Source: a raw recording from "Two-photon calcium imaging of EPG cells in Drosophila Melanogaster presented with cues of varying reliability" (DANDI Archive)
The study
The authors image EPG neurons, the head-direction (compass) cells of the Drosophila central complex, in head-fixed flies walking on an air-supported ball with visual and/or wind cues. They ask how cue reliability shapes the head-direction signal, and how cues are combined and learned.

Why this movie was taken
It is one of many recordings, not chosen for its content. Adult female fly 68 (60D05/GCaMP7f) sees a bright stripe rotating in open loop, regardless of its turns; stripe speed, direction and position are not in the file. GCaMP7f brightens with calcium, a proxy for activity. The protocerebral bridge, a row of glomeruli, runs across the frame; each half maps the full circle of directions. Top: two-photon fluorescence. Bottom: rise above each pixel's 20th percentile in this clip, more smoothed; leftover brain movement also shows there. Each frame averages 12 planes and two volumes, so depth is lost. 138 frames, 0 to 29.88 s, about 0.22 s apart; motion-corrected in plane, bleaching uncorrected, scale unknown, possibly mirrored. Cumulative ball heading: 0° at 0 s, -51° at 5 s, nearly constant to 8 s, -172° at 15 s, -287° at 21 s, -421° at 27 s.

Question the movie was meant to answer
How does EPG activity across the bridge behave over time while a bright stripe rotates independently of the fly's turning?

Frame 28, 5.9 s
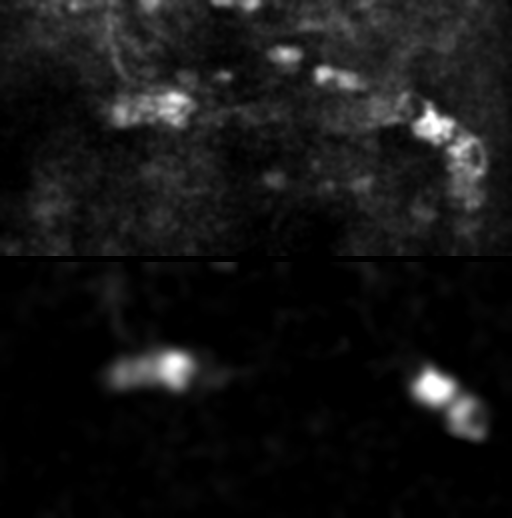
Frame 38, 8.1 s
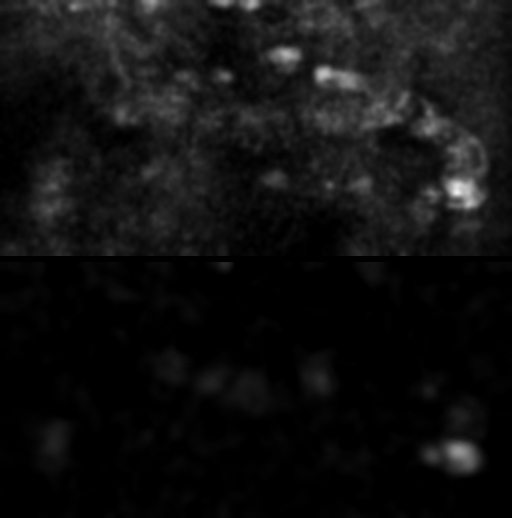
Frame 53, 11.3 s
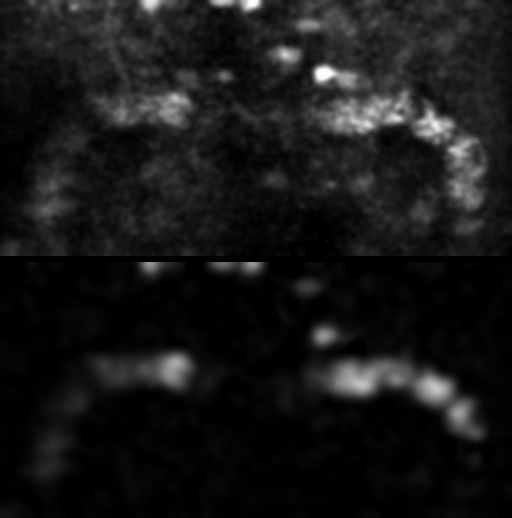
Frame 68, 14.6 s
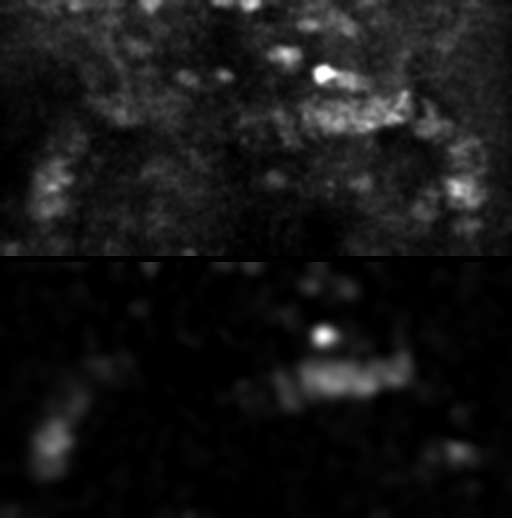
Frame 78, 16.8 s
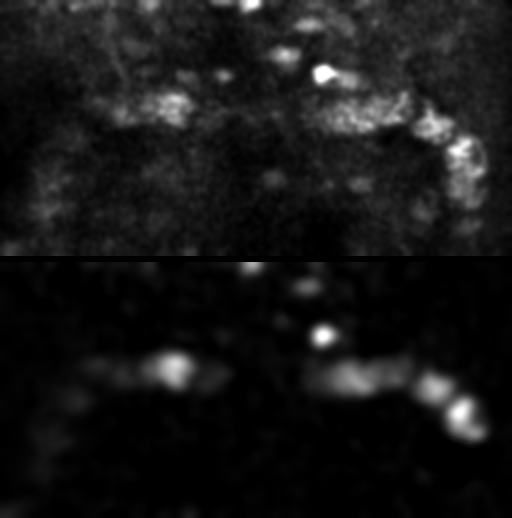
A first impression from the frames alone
The bump seems to split at the seam into two flanks that meet on the far side of the map. Seen: after the seam visit at 9.4-10.0 s, a lateral pair and a separate mid-medial site are both active at 10.9 s, one on each side of the seam, with a gap between. At 11.3 s the gap fills over about four glomeruli, and by 11.8 s the peak lies between them. Similar pairs flank the seam at 16.1-16.8, 22.0-22.5 and 28.1 s, but then the medial branch fades, so the apparent 'brief turn back' may be the losing branch of a split. Known: a ring attractor normally allows one winner. Inference: the input may drive two mirror-image directions at once and competition picks one. At about 0.22 s sampling, a fast jump plus calcium decay could imitate a split.

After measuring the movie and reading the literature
Fly compass signal sometimes shows two peaks
While a stripe circled one fly, the patch of brain activity that marks its heading left one edge of the compass as two patches in four of five passes; in two of those the patches stayed together for several frames and closed on the far side.

What cannot be tested comes first: stripe position is absent, volumes are averaged in pairs, planes are merged, and no second slow trial was available. The cause is open.

The compass normally carries one patch of activity per half of the protocerebral bridge. In this movie it visits the seam of the map five times, and four of five departures light two flanks. In the target departure the medial flank climbs from 0.15 to 0.75 of its range in frames 49-53 and the lateral one from 0.31 to 0.57, while the glomeruli between stay at or below 0.15 until frame 52 and then fill. The medial flank begins near zero, so it gains calcium. Deconvolved frame 51 fits one bump poorly (R2 0.36-0.38) and two well (0.85).

The evidence is uneven. The strict raw test passes in 5 of 138 frames and in none of the target event; raw model comparison was neutral at frames 51-52; and the left half does not show the matching pair at 51. In the third departure the flanks match across halves in 104-106, and the medial signal holds at 0.72-0.73 for three frames, unlike decay. In the second the medial flank has mostly faded before the gap fills. In the fourth only frame 129 needs two bumps, so averaging a jump within one frame could make it. Thus two of four splits are multi-frame and merge on the far side; in the other two the first reader's 'medial branch fades' is right. Medial comes first in three events, lateral in the target.

Averaging two volumes can make false pairs in single frames, and merged planes can mix signals. They are less able to explain flanks held over several frames. The file is the whole recording, so excerpting is not the source, but a doubled frame interval is possible and would strengthen the jump rival.

The same fly's two faster movies never pass (0 of 2), a closed-loop fly gives 0 of 183 frames, fly 65 was untraceable, and fly 62 passes in 15 frames with a soma over its midline. An ambiguous visual map is one account; self-motion conflict (turns -8 deg at the unsplit exit, -48, -18, -52 at split ones) and loss of the visual anchor remain.

The nearest paper opened, PMC11349202, stores two maps but keeps one bump. The source passages do not describe a split; Extended Data Fig. 7 was not seen. What is left is a pattern in one movie that merits stripe alignment and faster imaging.

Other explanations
1. Single-bump jump plus calcium decay and frame averaging. For: each frame averages two volumes, so a jump inside a frame shows both places; event four has one such frame; events two and three weaken under slower assumed decay (frame 104 one-bump R2 0.65 to 0.83); if true frame spacing is doubled this gets easier. Against: frame 51 has both sites rising, at frame 103 both rise again (medial 1.09 to 1.17, lateral 0.18 to 0.46), and the medial plateau in 105-107. No jumping-bump simulation was run. About 30% for events one and three, likely for event four.

2. Self-motion against vision, about 25% as cause. For: turns at the exits were -8 deg at 4.4-5.2 s (the exit with no split), then -48, -18 and -52 deg at split exits. Against: -18 deg is small, heading is sampled at 1 s, and turn rate against seam-signal change is r = 0.21, within shifted controls (-0.30 to 0.31). The fourth exit lies past the heading record, so its value is not data.

3. Loss of visual anchor, for example stripe behind the fly, with two sites re-forming: about 25% as cause; untestable without stripe position.

4. Movement, depth projection or soma light: about 5-10%. Right and left pairs match in frames 77-78 and 104-106, but not at 51; z motion was not measured.

5. Cross-fade of two fixed broad bumps: against it, flanks at frame 51 (0.55, 0.56) exceed the gap (0.06), and R7, R6, R5 light in order in three of four events (77, 79, 81; 103, 105, 107; 129, 130, 135), though R6 and R5 tie at 53 in the target event. Remaining share small.

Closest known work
Nearest opened: PMC11349202 (passages), a spiking model in which training with two bars stores two representations in ring-neuron-to-EPG weights while ring dynamics keep a single bump; it also cites fly work where the bump skips half the population. Same: two-valued visual map. Differs: model, two bars, one bump at a time. Left as new: two concurrent peaks per half with one stripe, in 2 of 5 seam exits of one movie.
PMC5328262 (passages): model; with two bars the compass transitions between them, said to match Seelig and Jayaraman. Differs: alternation.
PMC12321575 (passages): source study; bump follows or ignores shifted cues; map inversion learned. No split found.
PMC5440168 (passages): 'two bumps' there means one per bridge half, the normal doubling.
PMC11446847 (passages): bilateral, predicted-inhibitory visual interactions; anatomical background only.
PMC9584540, PMC8425968, PMC13450861: search openings only, not opened.
From memory, untested leads: Kim 2017, Kim 2019, Fisher 2019.

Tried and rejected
- PCA phase map: replaced by anatomical bins, since mirror-like motion could bias it.
- First valley test: counted adjacent seam bins and gave 11 and 20 frames in the same fly's other movies, so it did not discriminate; replaced in a check.
- 26 two-bump frames by raw model selection: not used as a count; it missed frames 51-52 and includes frames far from the seam exits.
- Direction index as proof of two bumps: rejected, a shuttling single bump gives the same.
- Turning as trigger: no reliable relation, but small sample.
- Ten searches found no split bump in openly licensed papers.
- Not run: jumping-bump simulation, unaveraged volumes, single planes, stripe alignment.
- Corrected since the first draft: the number of seam exits, the flank order in the target event, and which events merge.

